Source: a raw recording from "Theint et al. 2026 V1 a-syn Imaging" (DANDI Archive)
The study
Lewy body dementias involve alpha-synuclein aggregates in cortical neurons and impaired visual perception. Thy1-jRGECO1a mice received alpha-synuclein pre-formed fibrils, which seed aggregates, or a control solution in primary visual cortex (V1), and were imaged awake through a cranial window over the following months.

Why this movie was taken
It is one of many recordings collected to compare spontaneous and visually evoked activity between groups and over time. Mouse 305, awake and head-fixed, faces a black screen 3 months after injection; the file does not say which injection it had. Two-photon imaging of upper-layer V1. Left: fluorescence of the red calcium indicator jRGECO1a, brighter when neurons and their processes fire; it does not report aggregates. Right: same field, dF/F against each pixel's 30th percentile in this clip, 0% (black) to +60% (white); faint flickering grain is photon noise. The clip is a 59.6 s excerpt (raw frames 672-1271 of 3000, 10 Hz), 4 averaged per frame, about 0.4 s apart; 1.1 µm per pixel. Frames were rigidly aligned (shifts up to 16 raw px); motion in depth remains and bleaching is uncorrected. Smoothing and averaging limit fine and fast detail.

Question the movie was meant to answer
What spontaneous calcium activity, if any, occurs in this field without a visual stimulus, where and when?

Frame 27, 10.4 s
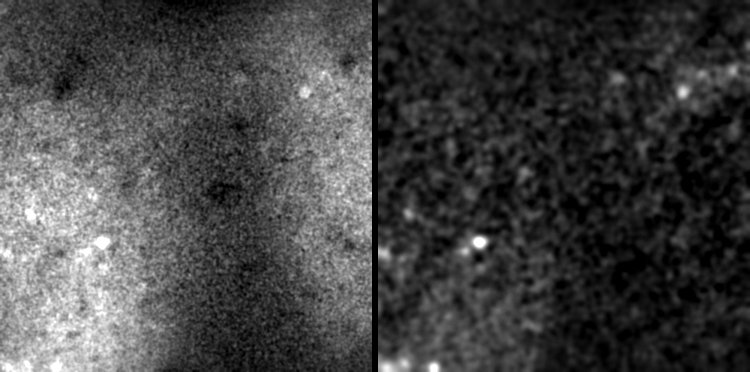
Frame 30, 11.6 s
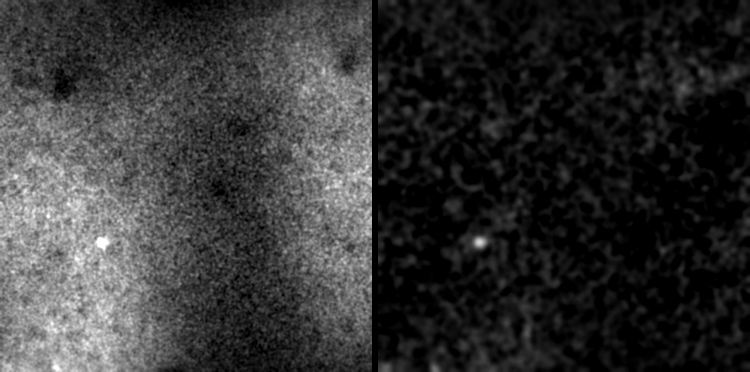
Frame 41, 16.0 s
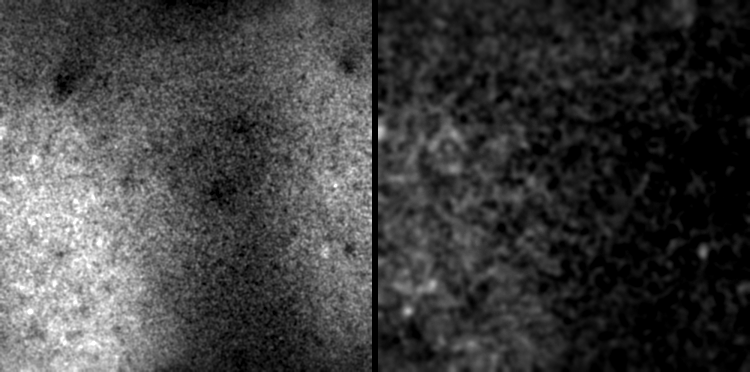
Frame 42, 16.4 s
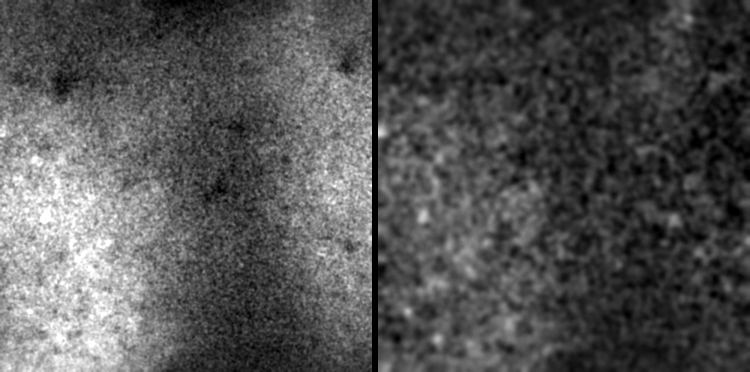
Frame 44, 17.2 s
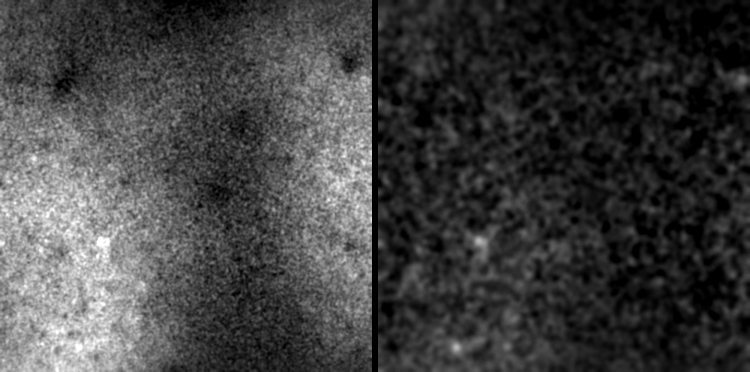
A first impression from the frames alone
One neuron holds seconds-long activity without a stimulus, and its firing pattern changes late in the clip. Frames: the cell stays far above its neuropil from 10.0 to 13.6 s, fires again at 17.2-18.4 s, is mostly silent for about 20 s, then returns in shorter or interrupted bouts (39.2-40.8, 43.2-48.8 and 56.4-58.8 s). Known: somatic signal in Thy1-jRGECO1a mice halves in under 0.2 s, so one burst would not last this long. Inference: renewed spiking is likely, as persistent recurrent drive, arousal-linked bursting or abnormal excitability. The change from sustained to interrupted bouts could be a state change or a slow change in the plane through the cell.

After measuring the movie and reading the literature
Unusually active neuron fires in seconds-long bouts
One nerve cell in a mouse's visual cortex switched on for about 2 to 6 seconds at a time, five times in a minute with only a black screen in view; similar but mostly less persistent cells appear in all five other recordings opened, and the claimed late change in its pattern depends on how bouts are counted.

Not testable here: the full 3000-frame 10 Hz trace, running and pupil records, injection status and spikes. The cause of the bouts is therefore untested.

What is seen is one neuron with five main bouts in one minute of black screen, starting at 10.0, 17.2, 39.2, 43.2 and 56.4 s and lasting about 2-6 s. Each is a soma-shaped rise of some 20-33%. Individual control regions rarely reach 21%, so the evidence is the sustained runs, not single frames. The bouts do not follow neuropil, field brightness, in-plane shift, static somata or dark landmarks.

Renewed drive within each bout is well supported. One brief burst, even with a half-decay of 0.39 s, would stay high for at most three averaged frames, whereas bouts last 5-15 frames; published half-decay in these mice is 110-180 ms. Repeated spiking is the simplest reading, but is inferred.

The claimed late change is undetermined. The late bouts contain dips: without gap bridging the early bout is longest at two of three thresholds. With bridging, the late bout is longest at two thresholds and ties at the third. The flat early top is partly saturation; the less clipped panel and a common clip make the early bout the more variable. The imaged plane also shifts modestly at about 30 s, between early and late bouts. Five bouts cannot settle it.

The cell is in the tail, not unique. Runs of at least 3.2 s occur in 60 of 567 active regions across the five other movies, with few in inverted-trace controls. Yet only 5 of those 567 match its total on time, which counts against calling it ordinary. The same neuron fires in bouts in the gratings recording.

Measurements against a purely cell-intrinsic reading: six of 188 other regions covary with it, against at most two after time shifts, and image components elsewhere explain half its trace. Shared activity or arousal, with some depth motion, could do this.

Processing could not create the bouts at one soma, but it limits the claims: four-frame averaging hides events within bouts and blurs offsets, the fixed contrast clips their tops, alignment leaves depth motion, and the 60 s excerpt holds few bouts.

The nearest opened paper (PMC8376248) already describes recurrent spontaneous activity in re-identified V1 neurons. What remains new is one further example; nothing here bears on synuclein. The source paper could not be read.

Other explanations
(1) Shared drive (arousal or ensemble) sets bout timing, about 45%, compatible with the main explanation: 6 of 188 ROIs correlate above 0.3, against at most 2 for any time shift (p=0.008, threshold chosen by us); all six are positive in both halves. Counts against a purely cell-intrinsic cause. No running or pupil data. In darkness V1 excitatory cells were reported largely unresponsive to locomotion (PMC5030095). 
(2) Depth motion: as main cause about 5%. For, image components outside the cell explain 49% of its trace (shift control maximum 26%), and 60% and 35% within the early and late halves (control 95th percentile 42% and 24%); these components may be shared activity or motion and we could not separate them. Against, static somata and dark landmarks do not follow the bouts. 
(3) True late change of firing mode: about 10%; unbridged bouts favour it at two of three thresholds, other measurements do not. 
(4) Fibril-induced hyperexcitability: about 5%; injection and aggregates unknown. 
(5) Noise, bleaching, repeated frames: rejected.

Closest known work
NEAREST: PMC8376248 (opened passages): awake mouse V1 layer 2/3, spontaneous activity before a static screen, about 42% of neurons active in both of two sessions. Same: recurrent spontaneous V1 activity in re-identified neurons. Differs: GCaMP6, ensembles rather than bout length. Left as new: only one more example cell, with jRGECO1a, in a mouse of unknown treatment.
PMC9512619 (opened passages): prolonged calcium responses after fidgets, 47% of neurons co-active; a possible cause, behaviour unavailable here. 
PMC6181368 (opened passages): same reporter line type, V1, half-decay 110-180 ms; visually evoked. 
PMC5030095 (opened passages): excitatory V1 cells largely unresponsive to locomotion in darkness. 
PMC7459331 (opened passages): sparse prolonged-burst layer 2/3 cells, but to learned sounds in auditory cortex. 
PMC8643497 (opened passages): more spontaneous layer 2/3 activity 9 months after striatal fibrils; other region, group result. 
PMC11733020 (opened passages): aggregate-bearing motor cortex neurons hyperexcitable on patch-clamp. 
PMC11452489 (opened passages): plateau depolarisations can produce calcium transients; cultured neurons.

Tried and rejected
Rejected as sole causes of the bouts: in-plane drift, neuropil, field brightness, static-landmark contrast, ROI choice, one burst with slow decay. Withdrawn from the first draft: that the longest bout is late at every threshold; at 10% early and late tie with bridging, and without bridging the early bout is longest at 12% and 15%. Withdrawn: plain 'ordinary'; the cell is in the top tail for on time. Long runs are not produced by the ROI rule alone (inverted traces 4 against 64). ROIs are local variance peaks, not curated cells, so counts are approximate. Not possible here: the 10 Hz trace over all 3000 frames, running and pupil comparison, unblinding, cell-attached recording. Gratings tuning untestable without onset times.

